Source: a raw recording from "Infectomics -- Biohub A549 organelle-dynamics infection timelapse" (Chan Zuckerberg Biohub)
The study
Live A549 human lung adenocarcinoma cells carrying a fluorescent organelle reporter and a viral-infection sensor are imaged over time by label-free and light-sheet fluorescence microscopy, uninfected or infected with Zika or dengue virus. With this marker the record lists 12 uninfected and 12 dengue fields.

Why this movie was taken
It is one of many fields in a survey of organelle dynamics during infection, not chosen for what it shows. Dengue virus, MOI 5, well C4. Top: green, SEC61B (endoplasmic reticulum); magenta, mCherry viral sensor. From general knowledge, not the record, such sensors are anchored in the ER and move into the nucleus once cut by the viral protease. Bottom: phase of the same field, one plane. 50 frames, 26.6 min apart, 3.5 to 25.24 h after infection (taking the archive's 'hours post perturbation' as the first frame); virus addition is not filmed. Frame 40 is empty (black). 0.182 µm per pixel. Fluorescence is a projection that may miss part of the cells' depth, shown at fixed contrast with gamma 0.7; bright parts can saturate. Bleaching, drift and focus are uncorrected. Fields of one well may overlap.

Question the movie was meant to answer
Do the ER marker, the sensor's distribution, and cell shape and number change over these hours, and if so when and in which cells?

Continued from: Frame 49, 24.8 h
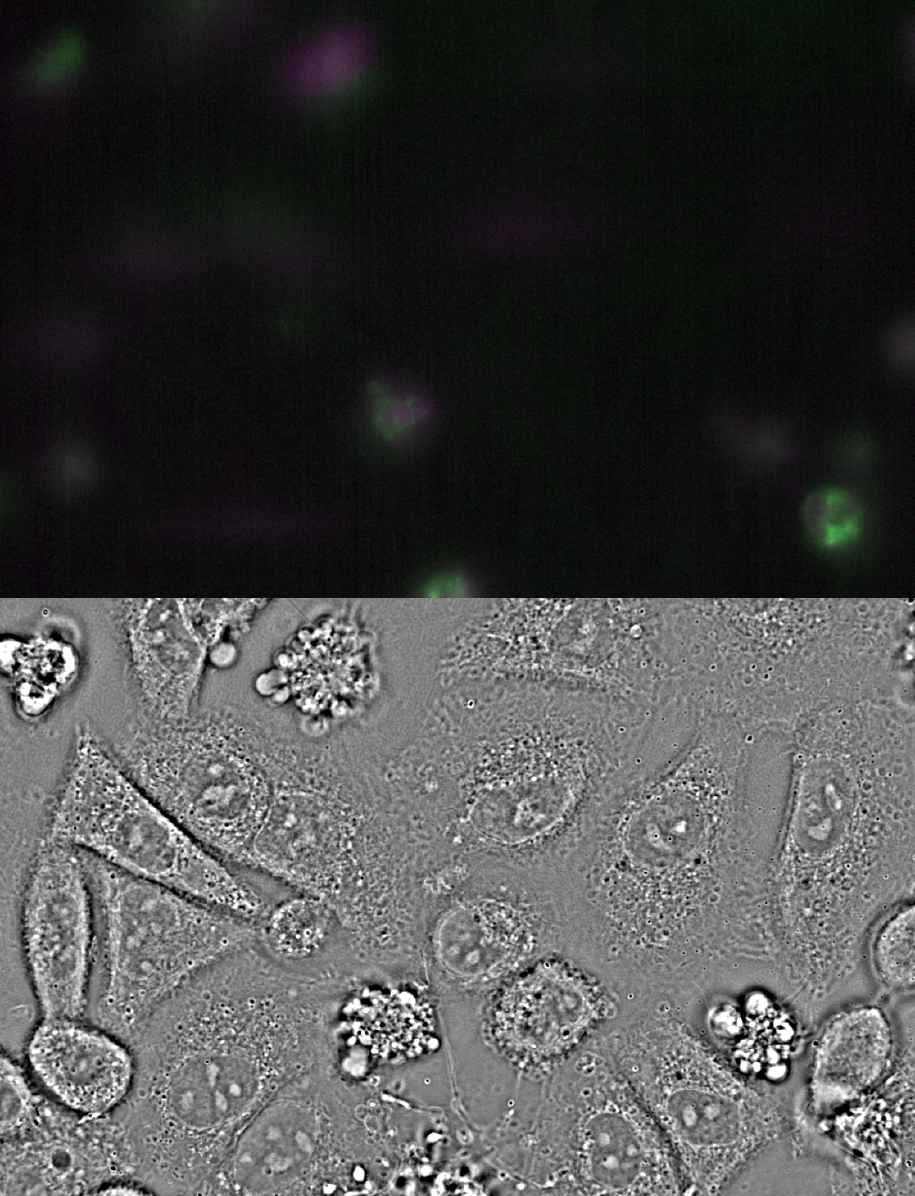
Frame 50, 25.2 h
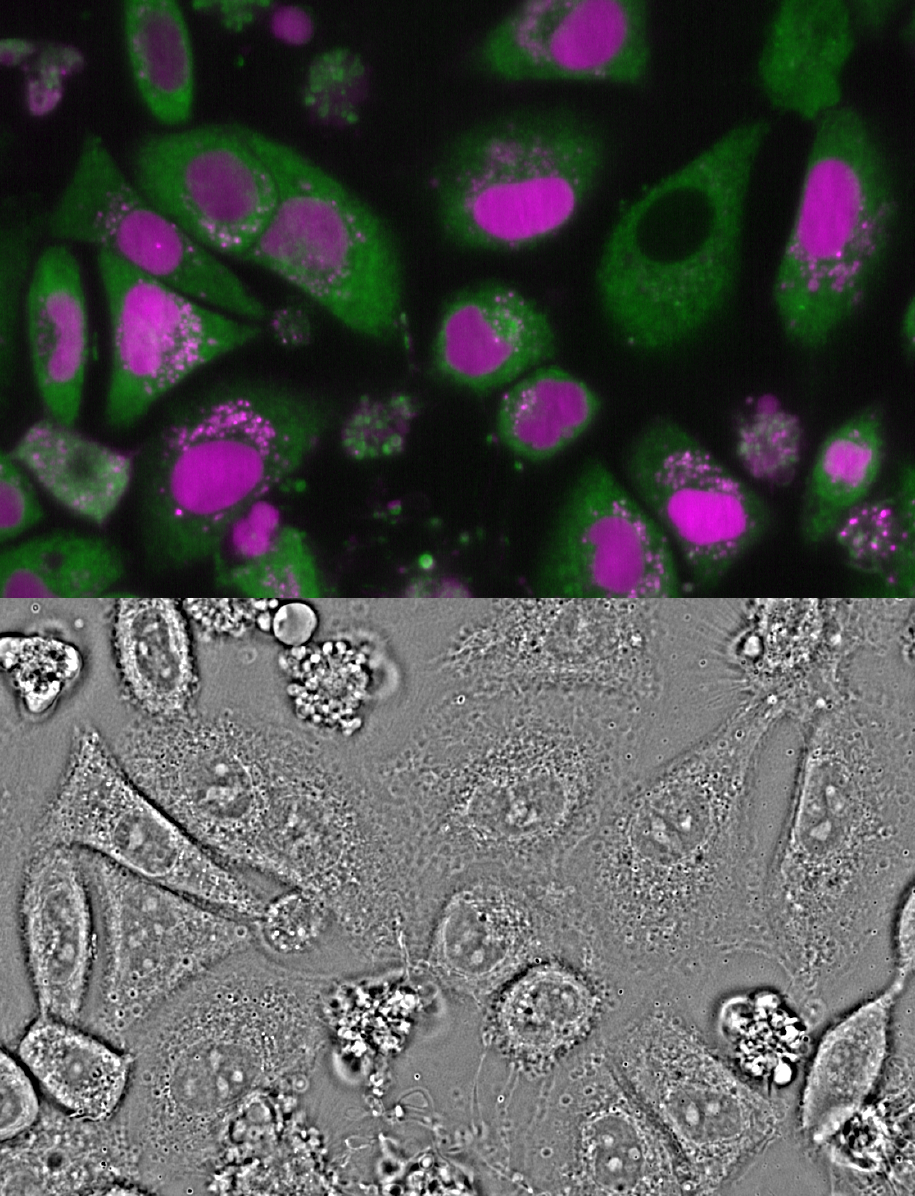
Death takes at least two more cells as the movie ends. At the lower edge, the flat cell with clear nucleoli at 24.8 h is a blebbed mass by 25.2 h, with a compact, bilobed mCherry-filled body, a condensed nucleus or bleb, beside its SEC61B. At the top edge, the triangular cell's neighbour has also broken into blebs and SEC61B vesicles. Near the upper right edge, one of the SEC61B-rich cells rounds onto retraction fibres. It has little mCherry, as always, and no distinct nucleus, so it could be entering mitosis or dying.

The triangular cell's corpse keeps SEC61B vesicles but has lost its nuclear mCherry; a smooth mCherry-filled body lying between the two top corpses could have come from either. At the right edge, the lower rounded body re-spreads with a refilled nucleus, joined by a thin bridge to its partner. That supports division over death.

Most survivors keep dispersed SEC61B and bounded nuclear mCherry, the other SEC61B-rich cell's nucleus still dark. Thus cell loss, nuclear mCherry and SEC61B level change far more clearly than ER layout. Three uninfected fields show no nuclear mCherry rise, no blebbed deaths and little late SEC61B loss, so these changes most likely follow from infection.

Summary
In these A549 cells, SEC61B marks the ER membranes where dengue is known to make and cut its polyprotein. The sensor should hold mCherry there until viral protease frees it to enter the nucleus. Nuclei were dark or nearly so at 3.5 h. Faint nuclear mCherry rose in three cells by 5.7 h, climbed steeply in individual cells from about 7 h, was widespread by 11.5 h and neared a plateau from about 13 h. Meanwhile diffuse cytoplasmic mCherry fell to about a quarter by 15.9 h with total mCherry little changed, so the sensor was redistributed. Puncta, probably lysosomes or aggregates, persisted. Cells with mCherry-filled nuclei still divided: one around 11.5-12 h, at least three around 14.6-16.4 h, and probably one at 24.4-25.2 h. Their nuclear mCherry dispersed at mitosis and returned in the daughters. One small cell shrank to a remnant by 9.3 h, and one was probably dying at 16.4 h. From about 20 h blebbing, apoptosis-like deaths accumulated, often within one 27-min interval, and corpses broke into SEC61B vesicles and mCherry-filled blebs. Most cells stayed attached, with SEC61B dimmer but spread through the cytoplasm.

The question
Largely answered. The sensor clearly changes: compare 3.5 h with 11.5 h. It becomes nuclear in nearly every cell with appreciable mCherry, but not in the SEC61B-rich cells, which carry little sensor, nor clearly in one mCherry-poor lower-left cell. Shape and number also change: divisions add cells (11.5 and 17.7 h), then death and detachment remove them (20.3-25.2 h). ER layout shows no lasting, sheet-wide rearrangement; local one-sided ER is confounded by focus and also occurs in uninfected cells. SEC61B level does change: from 15.9 to 25.2 h it falls by more than a third. In three uninfected fields nuclei stay dark, even after mitosis, no blebbed deaths were seen, and SEC61B falls by under a tenth over those late hours. Another dengue field of this well repeats the nuclear rise, the deaths and the SEC61B loss. Infection is therefore the likeliest cause, although the uninfected fields come from one other well and nothing here stains virus. Fluorescence at 22.1, 23.9 and 24.8 h is out of focus and frame 40 is empty, but phase covers the focus failures.

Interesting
1. Nuclear mCherry does not forecast death: the triangular and granular cells collapsed abruptly while equally bright or brighter neighbours survived. Death may depend on a later step or on individual cell state. Fairly sure here, but few cells. Test by tracking many cells with a caspase reporter and viral RNA or NS3 staining, with and without a caspase inhibitor.

2. The central cell's daughters stayed compact and intermittently blebbed, with lobed or indented nuclei, for about 9 h after division. Daughters in uninfected fields re-spread within about 1-3 h without lasting blebs. The left-hand cell's daughters and a pair in a sensor-free dengue field also flattened soon, so infection alone does not impose the delay. Its cause is uncertain. Test by comparing spreading times and nuclear shape after many mitoses, with actin and lamin markers.

3. SEC61B keeps dimming late in dengue fields but levels off in uninfected ones, so bleaching alone cannot explain it. Dengue represses host translation in other cells [PMC5225315], which would let a reporter run down; ER turnover is another route. It contrasts with a live reporter study in which perinuclear ER signal rose with dengue infection [PMC9640912], though that marked the lumen. The loss is clear in two fields of this well and weaker in a sensor-free dengue field; its cause is a guess. Test with endogenous SEC61B staining, a puromycin pulse and lysosome inhibition.

